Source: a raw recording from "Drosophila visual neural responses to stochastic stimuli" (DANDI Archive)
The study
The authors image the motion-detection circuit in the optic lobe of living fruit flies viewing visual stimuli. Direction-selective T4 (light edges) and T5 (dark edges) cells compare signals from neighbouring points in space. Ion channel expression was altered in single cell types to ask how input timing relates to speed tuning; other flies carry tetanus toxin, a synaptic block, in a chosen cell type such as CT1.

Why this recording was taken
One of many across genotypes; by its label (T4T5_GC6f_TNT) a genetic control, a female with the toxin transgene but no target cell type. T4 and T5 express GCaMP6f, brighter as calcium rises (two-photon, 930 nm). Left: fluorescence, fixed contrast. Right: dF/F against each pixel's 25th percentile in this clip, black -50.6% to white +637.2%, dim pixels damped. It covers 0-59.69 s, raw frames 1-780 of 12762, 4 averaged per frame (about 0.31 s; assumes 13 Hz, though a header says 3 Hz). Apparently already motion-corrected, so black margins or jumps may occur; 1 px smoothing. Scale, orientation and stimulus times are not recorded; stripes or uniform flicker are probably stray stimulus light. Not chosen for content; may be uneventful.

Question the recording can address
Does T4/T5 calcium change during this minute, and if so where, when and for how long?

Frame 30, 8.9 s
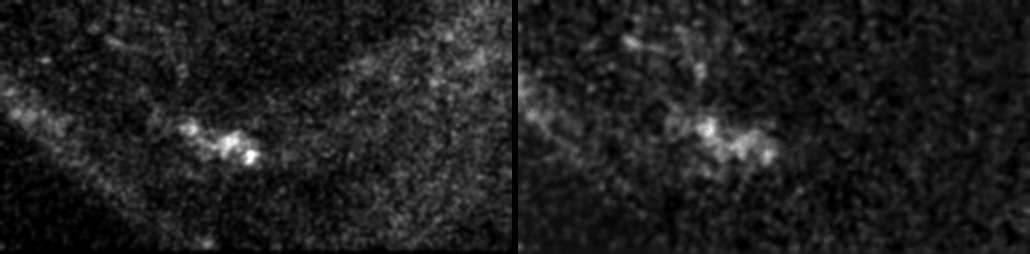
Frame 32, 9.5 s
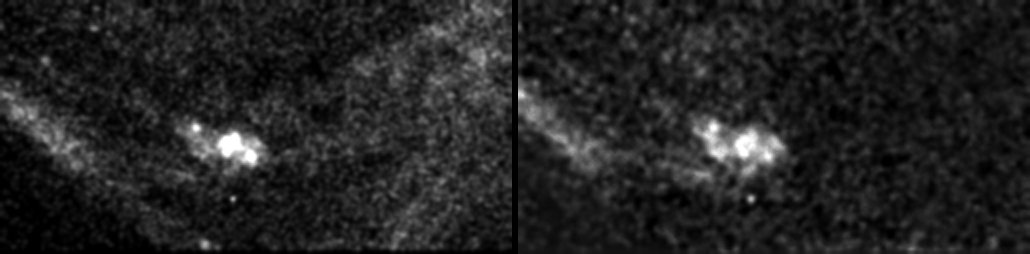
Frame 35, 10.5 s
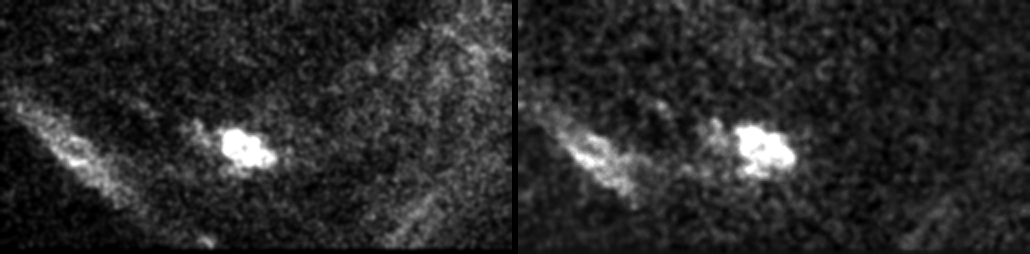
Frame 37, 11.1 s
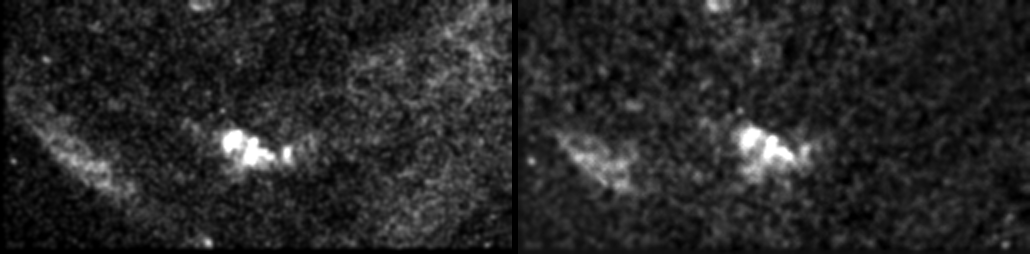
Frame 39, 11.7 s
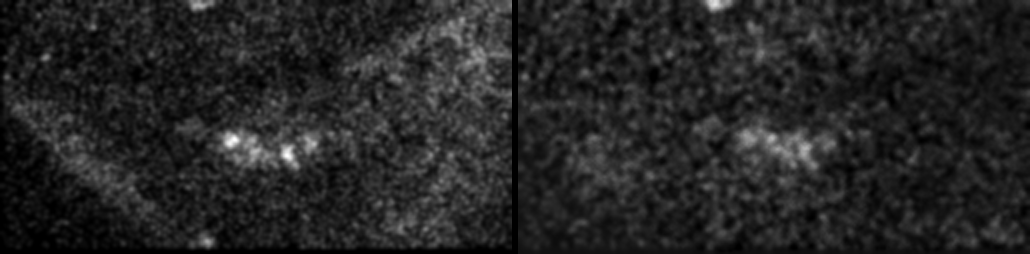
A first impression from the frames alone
The clump that leads the first and third light-rise responses is missing from the middle one. Seen in frames: at 8.9 to 10.2 s and at 58.8 s a small separate clump on the strip side is active beside the main cluster. At 33.5 to 36.3 s the main clumps reach high dF/F but this clump never stands out. The footprint therefore differs, as well as the timing (about 2 s of plateau, then a nearly simultaneous peak). Established: T4/T5 subtypes with different preferred directions send axons to different lobula plate layers. Inference: alternate light cycles may show different motion directions, so that a partly different set of subtypes or columns is driven. A stimulus that spares those columns, or adaptation, would do the same.

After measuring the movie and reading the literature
Small clump skips the middle light sweep
A small patch of motion-detecting nerve endings in a fly's brain brightens in the first and third brightenings of the screen but hardly in the second, most likely because the second is a different stimulus that these cells do not prefer or do not see.

What could not be tested comes first: the stimulus log is not stored, only 780 of 12762 frames are available, and layers and subtypes are not identified. The cause below is therefore inferred.

T4 and T5 cells report moving light and dark edges, and their axon terminals are sorted by preferred direction. The first reader noticed that a small clump beside a strongly responding cluster joins the first and third responses of this minute but not the second.

That is real for this clump: it responds in two of three light rises, the third being cut off. After subtracting local surround it gives 2.81, 0.29 and 0.95 dF/F over nine frames, while the main cluster gives 3.62, 2.22 and 3.09. The order holds for 49 of 49 placements of the outline, and in the second rise the clump barely exceeds nearby tissue. It leads the main cluster by one or two displayed frames. Shift is at most 0.3 pixel and texture elsewhere is unchanged. Averaging and smoothing treat all rises alike. The clump is nearly silent, not missing; its third response is about a third of its first; and the strip next to it falls too.

The best explanation is ordinary. Background light climbs over about five seconds, as when an edge fills a screen, and four of the five other movies share its clock. While the clump loses its response, a patch at the top of the field gains one, at both the rise and the fall of light. General adaptation would not do that. Successive rises are therefore probably different stimuli.

The support from other flies is limited. One of five, of the same genotype, repeats the graded pattern: its leading end gives 1.95, 0.53 and 1.40. In an unselected whole-field comparison, two of five have a clearly different second footprint (2688 and 2761), two are unresolved, and 3050 shows no such difference. The main movie is itself borderline by that measure, because its large cluster responds every time. My earlier count of four rested on selected pixels and is withdrawn. Also against a simple two-direction alternation: response latencies do not reverse, and in the second fly the trailing end is weaker in the third rise than in the second.

Direction is thus the likeliest but not the only difference; an edge path missing those columns would look the same.

Different T4/T5 terminals answering different edge directions is established, most closely in PMC8769539, also PMC5582866 and PMC5047565. Nothing new is left beyond one unlabelled example. The source paper could not be opened. Interest is low.

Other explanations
1. Different path, position, speed or contrast of the edge with the same direction, so that columns rather than a subtype are spared (inside 'stimulus differs'). For: the main cluster still responds. Against: nothing decisive. About 20%.
2. Random trial-to-trial variability under an identical stimulus. For: three rises only, threefold difference between cycles 1 and 3, borderline whole-field test. Against: repeat in 2306 and distinct cycle-2 footprints in 2688 and 2761. About 12%.
3. Adaptation or behavioural-state gain. For: cycle 3 weaker than cycle 1. Against: the top patch gains in cycle 2, the clump partly recovers, and a second fly matches on the same clock. About 8%.
4. Focus or lateral shift. Against: at most 0.3 px and unchanged texture; at most 0.3 px in 2306 too. Depth change was tested only through texture. About 4%.
5. Stray light, saturation or scaling. Against: survives linearisation, local subtraction and ROI movement. About 1%.

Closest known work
Nearest: PMC8769539 (opened). GCaMP6f imaging of T4/T5 axon terminals with ON and OFF edges in eight directions at 20 deg/s; subtypes separate spatially and tuning varies smoothly with position. Same: different patches of terminals answer different edges. Differs: direction is known there and each was presented at least twice. What is left as new here: nothing beyond one unlabelled example.
PMC5582866 (opened): selectivity of about 0.8 per layer for gratings and for ON and OFF edges; layers and directions identified.
PMC5047565 (opened): lobula plate response regions shift with motion direction and partly overlap; gratings, GCaMP5.
PMC5737883 (opened): ON/OFF motion background; not a direct match.
PMC12488493 (search abstract only): preferred direction across the eye.

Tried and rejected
Motion or focus; stray light; saturation; ROI choice. Whole-cluster footprint correlation was insensitive: c1-c2 0.90, c1-c3 0.96 and c2-c3 0.96, within-cycle 0.98. My first multi-movie test chose pixels by their peak in the same three windows, which biases correlations downward; by it I had counted four of five movies. Without selection only two of five clearly pass, so the count was cut. A clean sweep reversal was not shown. 3046's background trace is unusable because cell light leaks into it.

